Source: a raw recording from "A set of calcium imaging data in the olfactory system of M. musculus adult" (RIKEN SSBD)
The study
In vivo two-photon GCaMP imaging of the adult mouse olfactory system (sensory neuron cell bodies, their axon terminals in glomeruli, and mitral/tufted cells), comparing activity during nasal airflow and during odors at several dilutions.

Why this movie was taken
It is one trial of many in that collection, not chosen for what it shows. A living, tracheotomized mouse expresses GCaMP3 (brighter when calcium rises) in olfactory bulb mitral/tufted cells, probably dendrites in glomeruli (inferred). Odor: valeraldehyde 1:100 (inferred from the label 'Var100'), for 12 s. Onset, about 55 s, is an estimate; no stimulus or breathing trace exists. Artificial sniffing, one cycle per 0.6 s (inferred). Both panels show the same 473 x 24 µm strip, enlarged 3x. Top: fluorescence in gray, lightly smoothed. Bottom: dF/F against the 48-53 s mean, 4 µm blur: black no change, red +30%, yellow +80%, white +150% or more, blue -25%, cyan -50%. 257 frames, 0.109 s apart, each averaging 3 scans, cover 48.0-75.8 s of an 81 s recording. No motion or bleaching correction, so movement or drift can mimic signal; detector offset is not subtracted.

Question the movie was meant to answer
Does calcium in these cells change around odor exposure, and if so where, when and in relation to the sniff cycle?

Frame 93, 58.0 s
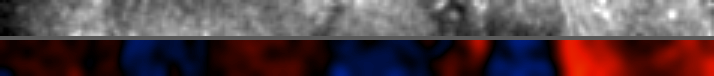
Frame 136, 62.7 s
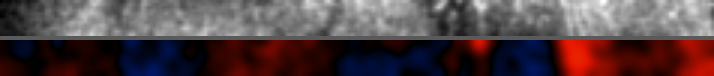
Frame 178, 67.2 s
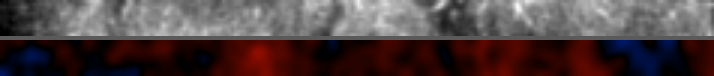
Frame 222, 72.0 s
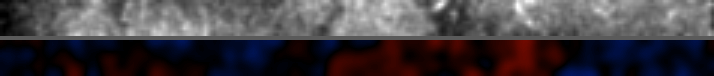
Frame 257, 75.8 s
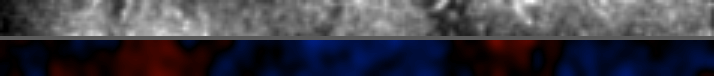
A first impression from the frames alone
Sharp-edged suppression with a lost sniff beat, then a rebound that outlasts the odor by many seconds. The dim neighbor is low already at 55.1 s, when much of the field is in a sniff trough, and then fails to rejoin the next beat while the tissue beside it becomes strongly active. It stays low to 67.0 s, is raised by 67.2 s, and remains raised to 75.8 s, with its curved process standing out at 68.6 and 73.4 s. The patch beside the cleft lies far from the strongest responder yet behaves similarly, so distance alone does not set who is suppressed. Lateral inhibition is a plausible cause, but reduced receptor input to those glomeruli (odor antagonism at receptors or fewer airflow-driven spikes) would also erase the beat. The long rebound is slower than GCaMP3 decay and could involve lasting disinhibition, persistent tufted-cell firing or drift.

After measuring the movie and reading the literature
Odor quiets two glomeruli, which then overshoot
In four of four repeat trials in what looks like one field of a mouse olfactory bulb, an odor that excited some glomeruli dimmed two other patches and cut their sniff-by-sniff calcium beat to roughly a third, and after the odor ended both became brighter than before, one of them for at least the eight seconds that the movie still ran.

What could not be tested comes first. There is no blank trial, inert dye, focus record, sensory-axon recording or drug, so the cause is open. All four trials use one odor and appear to come from one field.

The mitral/tufted signal in this strip pulses with every artificial sniff before odor. When valeraldehyde arrives, two patches diverge from their excited neighbors. A search of every column, without choosing regions beforehand, finds just these two: one at the cleft, one beside the strongest responder. In 4 of 4 trials their pulse shrinks, to 38-42% in the dim glomerulus and 27-43% in the cleft patch; the control glomerulus R3 keeps 74-93%. Both also darken by about 12-13% on average. That part is less specific: R3 darkens too in 3 of 4 trials, and relative to it the dim glomerulus falls by only 2-5% in those three. Bleaching or broad weak suppression may contribute.

The low value at 55.1 s is a normal sniff trough; the first missing peak comes at 55.2-55.4 s.

After the odor both patches overshoot in 4 of 4 trials, crossing baseline by 67.1-67.7 s and peaking 1.4-3 s after offset. R3 does not. The dim glomerulus is still 11-13% up when the excerpt stops, so its true duration is unknown. It ends 9-13 points above the cleft patch in 4 of 4 trials. Whether the cleft patch has recovered depends on the reference: nearly so against its own baseline, not against declining R3. I withdraw my earlier emphasis on an enlarged pulse: scaled to the raised mean it is not significant (p=0.16).

Could processing make this? Averaging three scans and light smoothing cannot create a seconds-long change; dropping the gamma correction or aligning frames leaves the overshoot. The unsubtracted offset makes percentages approximate. A single imaging plane cannot exclude focus change, though the two-patch pattern locked to odor offset makes it unlikely (about 7%).

For mechanism, reduced feed-forward drive (about 45%) and lateral inhibition (about 40%) are nearly level. Published dual-color imaging found mitral/tufted suppression nearly always matched by reduced glutamate. The first reader's distance argument is incomplete, because the cleft patch touches another excited patch; R3 touches it too and keeps its pulse, so contact alone is not enough.

Homma and colleagues (2013) reported odor-inhibited glomerular regions, and rebound firing in 4 of 7 inhibited juxtaglomerular cells. This is a new case of that kind. What remains new, in the passages read, is a several-second mitral/tufted overshoot that differs between two patches. The likely source paper could not be opened and may already plot it.

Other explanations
1. Lateral inhibition from excited glomeruli (about 40%). For: both patches abut excited tissue (dim touches the strongest responder and the bright spot; cleft touches R2, +0.12 to +0.26 in odor). Against: R3 also touches R2 yet keeps 74-93% of its beat, so adjacency is not sufficient. Not excluded. The first reader's distance argument overlooked R2.
2. Overshoot from lasting disinhibition, persistent tufted firing or intrinsic rebound instead of relief from adaptation: undecidable here. Smaller relative beat in cleft fits a tonic source somewhat better.
3. Focus change or drift (about 7%). For: no inert fluorophore; dim's beat and mean scale together within error, as a focus gain would give; sub-pixel shifts do occur around odor. Against: 4/4 offset-locked, limited to two bordered patches, survives in-plane alignment, sign opposite to R3, and cleft's beat does not scale with its mean.
4. Bleaching: gives slow loss (R3, -6 to -11%), not an overshoot; but it, or weak broad suppression, may supply part of the odor-period fall.
5. Slow GCaMP3 decay: excluded, the overshoot follows a decrease and the responder is 80% down by 67.4-68.1 s.
6. Spill from neighbors: wrong sign for suppression.

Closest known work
Nearest: PMC3578271 (Homma 2013; opened). Same: odor-INHIBITED juxtaglomerular cells and 11% of 91 responding glomerular regions in mouse bulb; inhibited cells are continuously active, lose spikes (median -88%) and in 4/7 rebound above the pre-odor rate. Differs: dye imaging of juxtaglomerular cells, about 2 s pulses, rebound in single-cell spikes. Left as new, in the passages read: the overshoot in mitral/tufted glomerular signal, its several-second length and its different level in two patches.
PMC8059884 (Moran 2021; opened): pure glutamate suppression in 7.2% of glomerulus-odor pairs, nearly always matching M/T calcium suppression; no post-odor overshoot in the passages read.
PMC11908152 (opened): suppressed M/T glomeruli in awake mice, interglomerular inhibition modelled; a word search for rebound found nothing.
PMC7335155 (Zak 2020; opened): inhibitory responses in sensory-axon glomeruli, a peripheral precedent.
PMC13116878 (opened): airflow-driven basal glomerular activity permitting graded decreases.
PMC6397952 (opened): M/T cells responding to concentration decrements.

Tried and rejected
- 'Already low at 55.1 s' as early suppression: an ordinary sniff trough.
- 'Lost' beat: reduced to 27-43%, not lost.
- Enlarged post-odor beat in dim as a separate effect: raw 1.29x (p=0.03), mean-scaled 1.11x (p=0.16); withdrawn.
- Suppression of dim's mean as fully specific: R3 falls too in 3 of 4 trials; narrowed.
- Cleft fully back to baseline: true against its own baseline in trials 18 and 19, not relative to R3.
- Overshoot as mere amplification of the beat: cleft's beat does not grow.
- In-plane motion: first attempt failed, second returned suspicious exact zeros, grid search in a check replaced it.
- Search budget ended before one last ON/OFF glomerulus query.

